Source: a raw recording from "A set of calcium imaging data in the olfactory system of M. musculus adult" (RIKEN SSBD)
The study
Two-photon GCaMP imaging in living adult mice of olfactory sensory neurons and of mitral/tufted cell dendrites in olfactory bulb glomeruli, under controlled nasal airflow. Series vary airflow rate, odor, dilution, and periodic versus continuous airflow.

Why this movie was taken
It is one trial of many, not chosen for what it shows. The mouse is tracheotomized; GCaMP3 reports calcium in mitral/tufted cells (dendrites in glomeruli, inferred). Octylamine 1:100 (inferred from the file label) is given for 12 s, with artificial sniffing at one cycle per 0.6 s (inferred). Onset is not recorded; about 55 s is inferred from signals in sampled trials of the series, so it is not independent of the responses. Both panels show the same 382 x 24 µm strip, 0.66 µm per displayed pixel (enlarged 3x). Top: fluorescence, gray. Bottom: dF/F against the mean of 48-53 s: black no change, red +30%, yellow +80%, white +150% or more (clipped), blue -25%, cyan -50%. The 285 frames, 0.098 s apart, are each the mean of 3 scans and cover 48.0 to 75.8 s of an 81 s recording. The dF/F is blurred (4 µm), and detector offset, motion and bleaching are uncorrected.

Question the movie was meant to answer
Does mitral/tufted calcium change during odor exposure and with the sniff cycle, and if so where and when in the strip?

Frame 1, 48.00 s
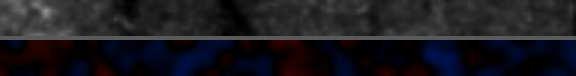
The strip crosses the input layer of the olfactory bulb, where sensory axons expressing the same odorant receptor converge on a glomerulus and release glutamate onto the apical dendritic tufts of mitral and tufted cells. When these dendrites depolarize, calcium enters through voltage-gated channels and NMDA receptors, and GCaMP3 brightens. Periglomerular and short-axon cells, many of them inhibitory, shape that drive, so a glomerulus can be excited, suppressed or left unchanged. Mouse glomeruli are typically 50-100 µm across, so this 382 µm strip could include several. Because the trachea is bypassed, nasal airflow is set by the experimenter; octylamine drawn in by artificial sniffs will test which tufts respond, and whether their calcium follows each 0.6 s cycle or sums across cycles.

For now the dendrites appear to be at rest, before the inferred odor onset. Resting GCaMP3 shows dim, mottled neuropil with a brighter patch near one end, perhaps denser or better-labelled dendrites. The dark oblique gap is probably a blood vessel or a border between glomeruli. Deviations from baseline are weak, of both signs and scattered in small patches, as expected from photon noise and slight motion; no glomerulus-sized domain stands out. One frame cannot exclude weak spontaneous or airflow-locked activity.

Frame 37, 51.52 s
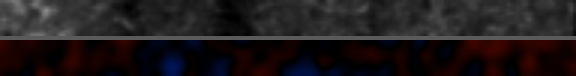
The mitral/tufted tufts show no sustained calcium rise before the inferred odor onset, but most of them follow a weak rhythm, probably driven by airflow alone. In the bright-patch end, in the block beyond the oblique gap and, less clearly, in the farthest neuropil, GCaMP3 swings by about ±5% every 0.60 s, the inferred sniff period, and these zones peak within about 0.03 s of one another. The dim tissue just before the gap shows no such rhythm although its neighbors on both sides do, so a brightness flicker shared by the whole strip cannot explain it; local tissue motion remains possible. In other rodents, about half of glomeruli receive airflow-evoked sensory input without odor (PMC13116878).

Two slower changes ride on the rhythm. Near 49.7-50.4 s the neuropil between the gap and the next dark border, about 90 µm wide and the size of one glomerulus, is about 5% brighter. At about 50.9 s a faint rise covers almost the whole strip, strongest in the dim tissue at about +10%. Both are weak and brief, so I would not call either a response.

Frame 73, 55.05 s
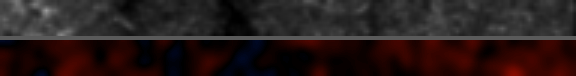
The mitral/tufted dendrites still show no sustained calcium rise up to the inferred odor onset, and their weak sniff-period rhythm continues. GCaMP3 in the first domain and the central block swings by about ±5-6% every 0.60 s, and by less in the farthest neuropil; the dim tissue before the gap again lacks it. Tissue shift within the image plane at this period is only about 0.1 µm, which makes sideways motion a poor explanation, though motion in depth is not excluded.

Slower changes are of similar size. Around 51.7-52.4 s GCaMP3 dips about 10% over some 150 µm on both sides of the oblique gap, then recovers. Because this dip ignores the probable glomerular border, slight tissue motion or shared noise explains it better than inhibition of one glomerulus. The weak opposite changes of the two sides at 53.29 and 53.87 s are no larger than the rhythm and carry no separate meaning.

At 55.05 s most of the strip is weakly up, strongest in the farthest neuropil at about +5-7%. A sniff-cycle peak is due at that moment, so airflow alone can account for it; only persistence or growth would mark odor-driven input.

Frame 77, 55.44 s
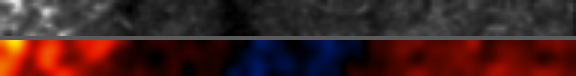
The mitral/tufted tufts at the brighter-patch end have begun a strong calcium rise, probably their first odor-driven input. They stay near rest through 55.24 s, then GCaMP3 jumps past +30% in places at 55.34 s and reaches about +80% at its peak by 55.44 s, averaging near +30%. The rise comes about when the next upswing of the airflow rhythm is due, which fits a first odor-laden sniff, and it is several times larger than any earlier swing. The same dendrites brighten in place, so tissue shift is an unlikely cause. The active domain is about 80 µm wide, cut off by the strip's end and sharply bounded inside, as expected if axons of one receptor type drive one glomerulus. Its patchy rise probably reflects unevenly activated or labelled dendrites.

The neuropil between the oblique gap and the next border is about 5% down. This dip is no deeper than the troughs of its earlier rhythm and falls where a trough is due, so it gives no evidence of inhibition. The farthest neuropil slips back at 55.34 s before rising to about +11%, so its 55.05 s rise was not the start of this response.

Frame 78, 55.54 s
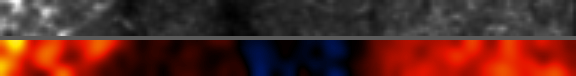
A second population of mitral/tufted tufts is now joining the response: the neuropil farthest from the brighter patch climbs from about +11% at 55.44 s to about +26% on average by 55.54 s, with roughly a quarter of its area past +30%. This calcium rise fills about 135 µm up to the strip's end and stops at the dark border, so it could come from one large glomerulus or two adjacent ones.

The first domain barely changes meanwhile, so its steep rise has slowed. The roughly 0.1 s lag may mean that the second group's sensory axons are less sensitive to octylamine or receive it later, but a weaker response would also cross the noise later.

The block between the gap and that border stays slightly below baseline, and the tissue between the first domain and the gap stays near rest. Such selective recruitment argues against a strip-wide focus shift and fits receptor-specific input. The central dip is still too weak to call inhibition. Both rises fall within one sniff cycle, so whether each later sniff adds to them is still open.

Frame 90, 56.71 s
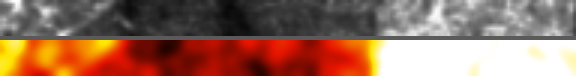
The far mitral/tufted tufts are summing odor drive from one sniff to the next. Their GCaMP3 climbs in steps: up by 55.73 s, flat at 55.93 s, up through 56.12 s to mostly around +145% by 56.32 s, little changed at 56.52 s, then higher again at 56.71 s. Rises about 0.6 s apart fit one burst of axonal glutamate per artificial sniff, with calcium or the slow GCaMP3 signal not decaying before the next. The odor thus greatly enlarges the weak rhythm that airflow alone seemed to drive.

The first domain keeps the same beat at a lower level. It dips near 55.93 and 56.52 s, when the far rise pauses, and its first two peaks are equal at about +34%, so presynaptic or periglomerular inhibition may have offset the second sniff. By 56.71 s it climbs to about +55%, so any such cap does not last. The far group has become the stronger responder, so its lag need not mean weak drive.

The central dip reverses and reaches about +30% in places by 56.71 s, against sustained inhibition. Its gradient beside the far domain suggests scattered or out-of-focus light, but weak recruitment remains possible.

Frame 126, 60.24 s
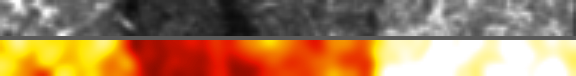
Both strong mitral/tufted populations now ride the sniff cycle under ongoing odor input while their mean levels diverge. GCaMP3 in the first domain rises and falls every 0.60 s, with peaks growing from about +83% at 57.50 s to +100% at 59.84 s and troughs from about +50% to +74%. The oblique process just inside its border joins by 57.89 s, probably a dendrite of the same glomerulus.

The far tufts sit at or above +150% at first, but their unclipped fluorescence peaks near 57.5-58.1 s and then sags, each cycle peak slightly lower than the last. Receptor adaptation, depression of axonal release or presynaptic inhibition could cause this sag. Because the first domain keeps growing, uniform bleaching is unlikely. In other mice, glutamate input to different glomeruli can facilitate or adapt over successive inhalations (PMC8059884).

The central block is recruited too, swinging between about +35% and +60%, with a stronger patch beside the gap. Its peaks come about 0.1 s after those of the far group, so light spilling over from there cannot be its main source; a separate glomerulus driven later in the sniff is more likely. The dim tissue shows almost no rhythm.

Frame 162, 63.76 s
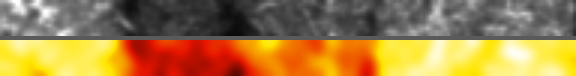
The two odor-driven mitral/tufted populations are converging: the far tufts keep losing calcium while the first domain gains it, both still pulsing once per sniff. In the far group, GCaMP3 troughs fall from about +140% to +110% and peaks slip just below +150% by 63.47 s; the unclipped fluorescence rise has shrunk by about a sixth since 60.4 s. The same patches stay strongest, so the whole group seems to weaken together rather than drop out dendrite by dendrite. The first domain grows from about +74-99% to +100-130% between trough and peak, so bleaching or a simple fall in odor supply does not easily explain the decline. Receptor adaptation, axonal release depression or presynaptic inhibition specific to the far glomerular input remain possible.

The central block swings between about +45% and +68%, strongest beside the gap, and again peaks about 0.1 s after the other two. That repeated lag supports its own recruitment. The dim tissue between the gap and the first domain wavers between about +20% and +50% without a trend and with hardly any sniff rhythm, perhaps scattered light plus irregular activity of its own.

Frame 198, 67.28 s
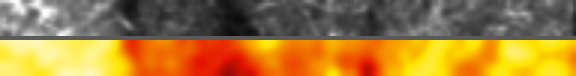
The two odor-driven mitral/tufted populations swap rank at about 65 s: the first domain is now the stronger. It has stopped growing, with GCaMP3 cycling between about +100% and +130-137%, while the far tufts sag steadily, their peaks from about +134% to +100% and troughs from about +110% to +70%. Opposite courses under the same airflow point to glomerulus-specific adaptation or inhibition rather than bleaching; in other mice, mitral/tufted output can adapt to repeated odor even while sensory input stays stable (PMC8474650). The lower far signal at 67.28 s is partly the ordinary fall within a cycle, as is the first domain's slip from its 67.09 s peak, so neither yet shows that a 12 s pulse begun at about 55 s has ended.

Sniff-locking is strong here in both groups and in the central block, which peaks about 0.1 s later and weakens slightly. The dim tissue between the first domain and the gap has no clear rhythm; it stays near +22-38%, then exceeds +40% from 67.09 s. Light scattered from the first domain or weak late recruitment could explain this.

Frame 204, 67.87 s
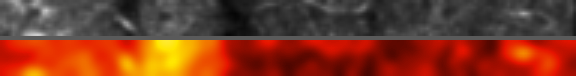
The sniff-driven input to the mitral/tufted tufts has probably stopped. In about 0.6 s, roughly one sniff cycle, GCaMP3 falls without a pause in the first domain from above +100% to mostly around +30-50%, and in the far tufts from about +80% to near +20-30% except for one persistent bright process. The central block drops with them. The upswing due at about 67.5-67.7 s does not come in any of the three, as expected if no fresh burst of axonal glutamate arrives. GCaMP3's own slow decay probably sets part of this speed. The timing fits the inferred end of a 12 s pulse near 67 s, though a brief interruption of the airflow itself would look similar.

The dim tissue between the first domain and the gap does the opposite, rising to around +70-90% at its core and stopping sharply at the gap. That rules out light scattered from the first domain as its main source. It is probably a separate glomerulus with an off-response, through release from lateral inhibition, rebound depolarization or delayed sensory input. A ring around a dark, soma-sized spot shows there as the tissue brightens; its proportions are unchanged from earlier, so activation explains it better than a focus shift. The short bright process at the border stays bright, so it may belong to either group.

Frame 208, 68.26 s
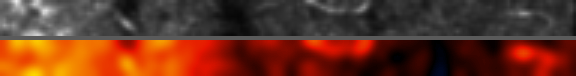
The mitral/tufted tufts now separate at odor offset: the far group goes quiet while the first domain is re-excited. Far GCaMP3 falls steadily from near +20% to baseline over most of that area, as expected if its axons get no new odor drive, and only the bright process near the strip's end stays above +30%. The first domain reaches its minimum of about +35% by 67.97 s, then climbs through 68.16 s to roughly +50-60%. Drive has therefore not stopped everywhere. Residual octylamine drawn in by another sniff, reaching only the more sensitive input, could do this; so could rebound, release from inhibition or airflow-driven input. One rebound is not proof that the sniff rhythm has resumed.

The neighboring dim tissue declines from around +70% to about +40%, so its off-response is fading.

In the central block, the curved process rises past +30% while the neuropil beside it fades. It may be a separately active dendrite, but a slight shift bringing it into view could look the same; the tissue shift in the plane is below about 1 µm.

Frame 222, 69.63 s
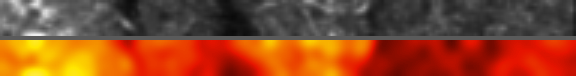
After odor offset the sniff rhythm returns to the mitral/tufted tufts. The central block rises from near +16% past +30% by 68.46 s and then pulses, with peaks of about +40%, +49% and +52% near 68.56, 69.1 and 69.7 s. That is within the range it held during the pulse, so the rise is a recovery of drive rather than a clear off-response. Its sharp far border suggests one glomerulus, and the earlier-brightening curved process was probably its first visible part. Residual octylamine or airflow itself could supply the input.

The first domain, near +55-66%, dips in step near 68.85 and 69.34 s. The far tufts return to baseline by 68.75 s while their bright process fades, then make a small rise at 69.05 s and a larger one, to about +20-30%, at 69.63 s. All these peaks come about 0.1-0.2 s later than the odor-period beat predicts, so either the timing of input within the sniff has changed or the sniff cycle itself slipped at offset.

The dim tissue goes its own way, climbing again to about +60-85% at its core near 68.75-68.95 s and falling to around +35% by 69.63 s, without a sniff rhythm.

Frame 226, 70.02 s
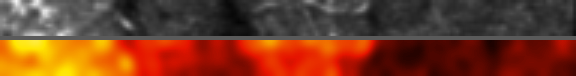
The far mitral/tufted tufts do not sustain their late rise: GCaMP3 falls steadily from about +20-30% at 69.63 s to about +10-15% by 69.93-70.02 s. With the smaller rise about 0.6 s before it, this looks like one weak response per sniff, to residual odor or to airflow alone, followed by calcium clearance and GCaMP3's decay.

The central block declines too, from about +50% to +36%, and keeps its sharp far border. The dim tissue beside the first domain slips to around +25%. The first domain sags slightly until 69.93 s, then partly recovers and stays near +60-65%, so its tufts probably still receive drive or clear calcium slowly.

This shared sag comes one sniff cycle after the dip near 69.4 s, which supports sniff-locking after the pulse. A small focus shift could also lower several regions together, although the first domain's earlier recovery while the central block stays low argues against that alone.

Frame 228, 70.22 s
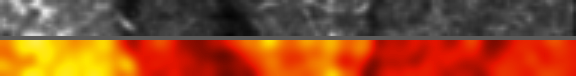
The far mitral/tufted tufts are excited again one sniff cycle after their 69.63 s peak and two after a weaker one at 69.05 s, so these rises form a recurring and growing series. Their GCaMP3 climbs from about +10-15% through about +20% to around +30% over most of the area in 0.2 s. The central block rises with them, from about +36% to +50%, while the first domain strengthens to around +75%.

Rise, decay and rise again at 0.6 s fits a burst of axonal glutamate with each artificial sniff, probably driven by residual octylamine or by airflow itself. Growth from cycle to cycle fits simple washout poorly.

The dim tissue beside the first domain stays near +25%, which argues against a uniform brightness change. Airflow-linked tissue motion could still recur at the same period and affect regions unequally, although in-plane shift at that period is only about 0.1 µm.

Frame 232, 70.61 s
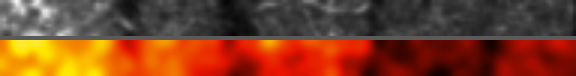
The far mitral/tufted tufts are clearing calcium after their latest excitation, completing another rise and fall one sniff cycle long. GCaMP3 falls from around +30% to about +10-18%, which fits brief axonal release followed by extrusion and the indicator's own decay. The tufts at the strip's end stay a little higher than those beside the dark border, but the two parts rise and fall together. A narrow low band separates them, so the far group may be two adjacent glomeruli sharing the same drive, or one glomerulus with a gap in its active dendrites.

The central block declines alongside, from about +50% to +33%, and the first domain sags only slightly, from about +75% to +69%.

The dim tissue moves the opposite way, climbing from about +26% to +43%. This again suggests a separate glomerulus, perhaps released from inhibition or driven independently. Its opposite sign argues against a uniform focus shift, and its changes so far do not keep the sniff rhythm.

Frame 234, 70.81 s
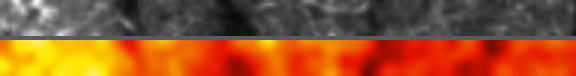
The far mitral/tufted tufts are excited again, one sniff cycle after their 70.22 s peak and two after that at 69.63 s. GCaMP3 climbs from about +10-18% through +20-25% to around +30-40% over most of the area within 0.2 s. Another rise on the 0.6 s rhythm makes sniff-period locking after the pulse convincing: each artificial sniff probably triggers a burst of axonal glutamate, and calcium largely clears before the next. Both parts of the far group rise together, and the low spot between them persists.

The peaks are still growing, so octylamine simply clearing from the nose fits poorly; airflow-driven input to a recovering glomerulus is the alternative.

The central block rises in step, to about +46%, and the first domain strengthens to about +77%. The dim tissue beside it changes little, near +45-50%. Its lack of coupling to the rhythm argues against uniform brightness modulation, but local airflow-linked motion remains possible.

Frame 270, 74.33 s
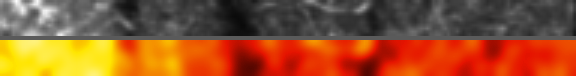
The dim tissue beside the first domain keeps generating calcium transients of its own, now several seconds after the inferred odor end. Its GCaMP3 reaches about +75-80% at 71.3-71.5 s, falls to near +36% by 73.1 s, then returns to about +55%. A quieter band separates it from the first domain, supporting a separate glomerulus. Repeated episodes fit a single rebound off-response poorly; recurrent bursting, perhaps driven by external tufted cells, or fluctuating inhibition is more likely. It has almost no sniff rhythm, although the tissue on both sides does.

The other groups stay locked to the sniff. The far tufts peak near +40% at 71.5 s and almost +50% at 73.25 s, with troughs lifting from about +20% to +30%, so their rhythm is still growing slightly. The first domain cycles between about +70% and +96% and strengthens slowly, outlasting GCaMP3's decay, so its drive persists, perhaps from octylamine retained in the nose or from airflow. The central neuropil cycles between about +30% and +50% with only a slight fall, and its curved process stays brighter.

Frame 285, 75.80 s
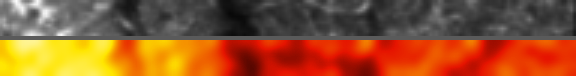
The far mitral/tufted tufts are still excited on the sniff rhythm, about 8 s after the inferred odor end. Their GCaMP3 falls to about +25% at 74.82 and 75.41 s and peaks near +48% at 75.02-75.11 s and +46% at 75.60-75.70 s. These peaks are one cycle apart and about seven and eight cycles after that at 70.81-70.91 s, so the phase held. The first domain cycles in step between about +80% and +100%.

The far peaks are larger than those near 70.8 s and the troughs are higher, although both have now leveled off. This fits washout of residual octylamine poorly and favors recovering airflow-driven input plus a tonic component, though airflow-locked motion in depth is not excluded.

The dim tissue rises to about +73% by 74.82 s and +85% by 75.41 s without following the cycle, and eases to around +60% by 75.80 s. This slow plateau supports a separate glomerulus with its own bursting or fluctuating inhibition. The central block slips to between about +25% and +41%, still pulsing with the sniff.

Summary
Receptor-specific olfactory axons excite mitral/tufted dendrites within glomeruli, and GCaMP3 reports the resulting calcium. From 48 to 55.2 s there is no sustained rise, only a weak swing of about ±3-6% every 0.60 s in most tufts, probably driven by airflow. At 55.34-55.44 s one glomerulus-sized domain at the bright-patch end rises, to about +80% at its peak. The far tufts follow from 55.44 s and climb in sniff-spaced steps to about +150% by 56.3-56.7 s. From 57.5 s the far group sags, reaching about +100% at its 67.09 s peak, while the first domain grows to a plateau cycling between about +100% and +135% by 62.3 s. The central block is moderately recruited, at about +35-68%.

From 67.2 to 68.8 s, near the inferred odor end, the rhythm is interrupted and far calcium returns to baseline. The first domain falls to about +35%, then recovers to cycle between +80% and +100% by 75 s. The central block falls to about +13% and returns to pulse near +30-50%. The dim tissue beside the first domain brightens at offset and repeatedly afterward, without a sniff rhythm. The far tufts regain growing sniff-spaced rises from 69.05 s. These different courses suggest glomerulus-specific drive, adaptation and inhibition.

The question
Yes, on both counts, with limits on cause. Calcium changes during the inferred odor exposure: the first domain from 55.34 s and the far tufts from 55.44 s rise far beyond the earlier swings, and the central block joins from about 56.3 s. Odor causation is less certain, because onset was inferred from similar responses and there is no clean-air trial.

The sniff-period modulation is clear before, during and after the pulse in the first domain, central block and far tufts. It grows from about ±3-6% before odor to about ±15-20% late in the pulse, and is almost absent in the dim tissue between two modulated zones. During odor the central block peaks about 0.1 s after the other two; before and after, all three peak nearly together. A shared brightness or focus change does not readily produce a zone without rhythm and another with its own lag, and in-plane shift at that period is only about 0.1 µm. Motion in depth is not excluded, and the sniff trace itself was not recorded.

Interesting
1. The far tufts weaken while the first domain strengthens (57.5-62 s) and then holds. This could mean glomerulus-specific receptor adaptation, release depression or inhibition. I am confident of the divergence, not its cause; imaging axon terminals alongside dendrites, with GABA-B blockade, could test it.

2. Airflow alone probably drives the rhythm before odor, as airflow-evoked input does in about half of glomeruli in other rodents (PMC13116878). Odor enlarges it and delays the central block by about 0.1 s, and after offset peaks come about 0.1-0.2 s later than the earlier beat predicts. Confidence is high in the rhythm and the central lag, low in the late shift, because the sniff cycle may have slipped at offset. Recorded sniff phase, clean-air trials and stopped airflow would tell.

3. The dim tissue brightens at odor end and again near 68.9, 71.4 and 75.4 s, perhaps an off-response followed by bursting in a separate glomerulus. A ring around a dark spot becomes plain there whenever the tissue is bright, but its proportions stay constant, so activity explains it better than a focus shift. Confidence is moderate in the activity, low in its cause; repeated trials and identified cell labels would help.

